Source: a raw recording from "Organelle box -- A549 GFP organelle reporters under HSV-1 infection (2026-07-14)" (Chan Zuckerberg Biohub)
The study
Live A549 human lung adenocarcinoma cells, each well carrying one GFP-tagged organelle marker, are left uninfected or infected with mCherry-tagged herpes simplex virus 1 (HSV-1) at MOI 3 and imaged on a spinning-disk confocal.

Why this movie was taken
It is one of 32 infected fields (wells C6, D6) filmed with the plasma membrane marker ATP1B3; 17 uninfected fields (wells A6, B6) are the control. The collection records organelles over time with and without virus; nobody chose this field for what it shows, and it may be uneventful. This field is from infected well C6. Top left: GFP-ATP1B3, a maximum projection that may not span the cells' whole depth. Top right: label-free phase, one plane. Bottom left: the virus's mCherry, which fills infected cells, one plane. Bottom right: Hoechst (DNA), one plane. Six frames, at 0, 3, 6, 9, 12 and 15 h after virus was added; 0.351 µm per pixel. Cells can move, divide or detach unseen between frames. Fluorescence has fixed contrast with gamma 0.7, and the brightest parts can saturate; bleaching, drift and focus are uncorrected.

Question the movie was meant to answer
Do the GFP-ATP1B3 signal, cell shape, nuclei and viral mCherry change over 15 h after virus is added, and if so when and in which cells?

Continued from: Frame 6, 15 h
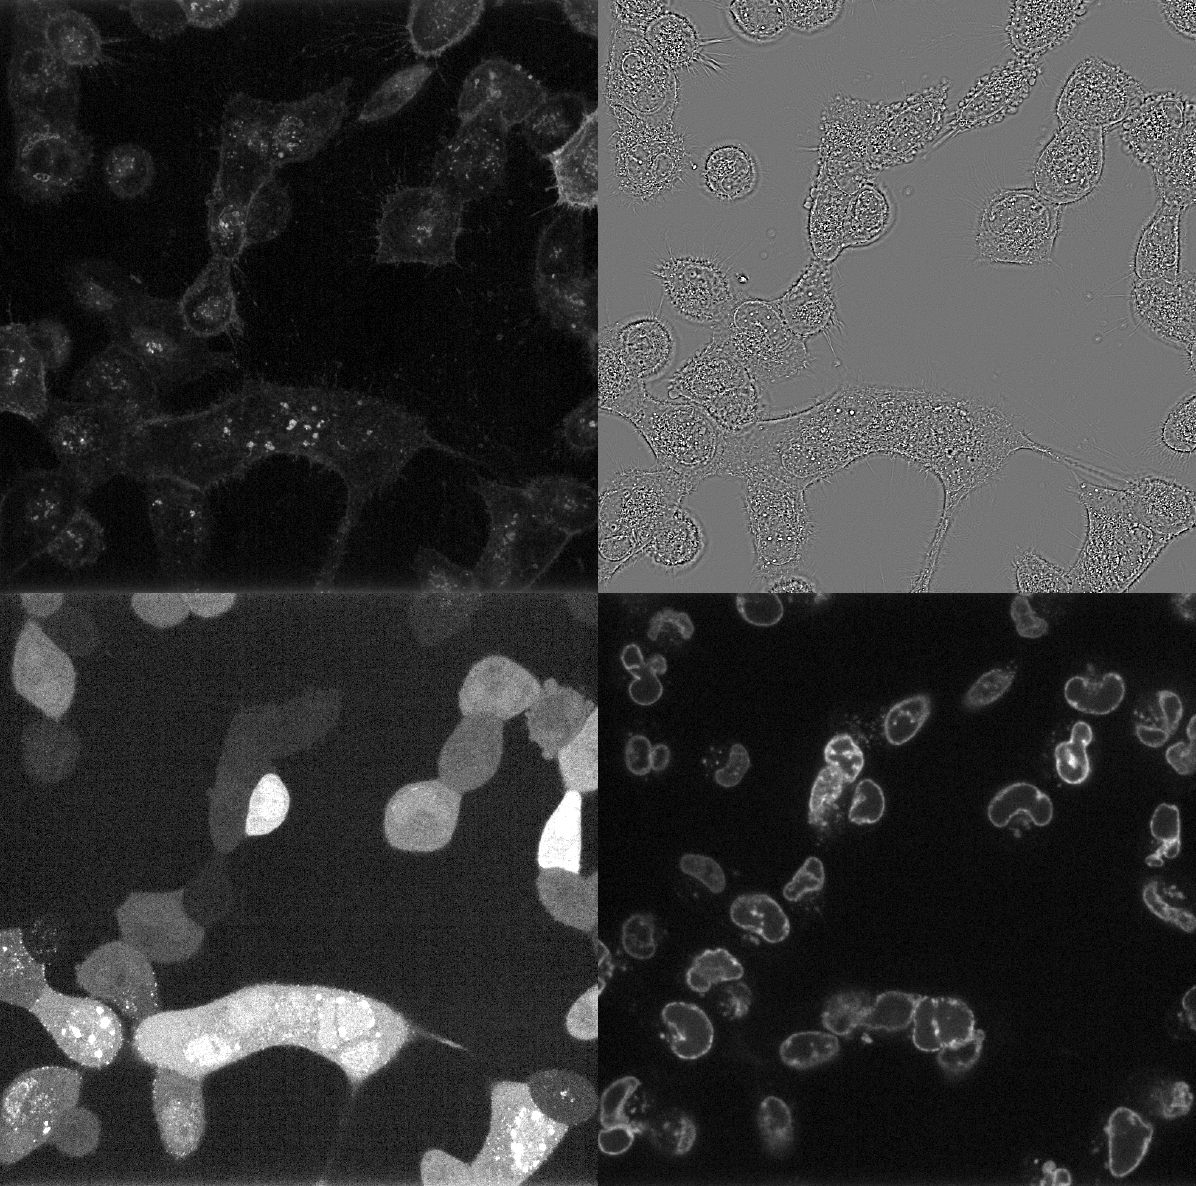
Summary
These A549 cells carried HSV-1 through staggered infections that remodelled nuclei, adhesion and membrane distribution. In other work, HSV-1 replicates in nuclear compartments that displace host chromatin (PMC6832731), while its proteins alter cytoskeleton and shut off host synthesis (PMC5850386, PMC7235440).

At 0 h the cells formed a flat, subconfluent sheet with ATP1B3 at borders and in small puncta. By 3 h some margins had retracted over anchored fibres, and ATP1B3 had dimmed by nearly a fifth, before any detectable mCherry. At 6 h mCherry appeared in one stretched cell and faintly in at least three others as contraction widened the gaps.

At 9 h about nine patches expressed it, many with hollow nuclei and rimmed DNA. By 12 h these were brighter, about ten more areas were dimly positive, and several nuclei crowded into one mCherry territory. At 15 h about nine in ten nuclei were positive. That territory had contracted into a smooth band, many cells were rounded or tethered by thin strands, and the little ATP1B3 left lay on dim edges and in internal puncta.

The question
Largely answered. All four features change. Retraction at some margins and slight ATP1B3 dimming come first (3 h), followed by contraction and the first mCherry (6 h), its spread with chromatin rims (9 h), and brightening and recruitment (12–15 h). Most strongly positive cells acquire hollow or rimmed nuclei, but one nucleus left of the gap hollowed at 9 h before detectable mCherry, and one cell rounded without it by 15 h.

Three uninfected fields filmed the same way separate these changes from imaging stress. Their cells spread until nearly confluent, while here cell cover falls from 85% to 37%. Their nuclei rarely show bright rims, against over half here at 12–15 h. Their perinuclear ATP1B3 drops by 14–30% in 15 h, against about 80% here. They also contain dividing cells; no mitotic figure is seen in this field. Two further infected fields contract and dim alike. The early loss of bright ATP1B3 puncta is not specific, since some uninfected fields show it too. What remains open is mechanism: less synthesis, faster removal or altered trafficking of ATP1B3, and whether cells retracting before mCherry are already infected or respond to neighbours.

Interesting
1. One mCherry territory encloses several nuclei without clear ATP1B3 borders (9–15 h), and at least one of those nuclei probably lay in a separate cell at 6 h. Viral glycoprotein-driven fusion is likely, but I am only moderately sure, because overlap or a pre-existing multinucleate cell could contribute. Frequent z-stacks, mixed cells with two cytoplasmic labels, and gB- or gH-deficient virus would test it.

2. mCherry is punctate in the multinucleate territory and several lower cells, but smooth in the equally bright or brighter blebbed cell above the gap (9–12 h). Expression level alone therefore does not explain it. By 15 h the brightest cells saturate, which could hide puncta. The puncta could be reporter aggregates, lysosomes or viral assemblies. The pattern is clear, the identity unknown; capsid, lysosome and ICP8 co-staining would help.

3. ATP1B3 changes from many fine puncta to fewer, larger bodies between the crowded nuclei (12–15 h), while the signal around them fades. This could reflect endosome or Golgi clustering, or fused cells pooling organelles. I am moderately sure of the change; Rab5, LAMP1 and GM130 labels and surface-ATP1B3 antibody would test it.

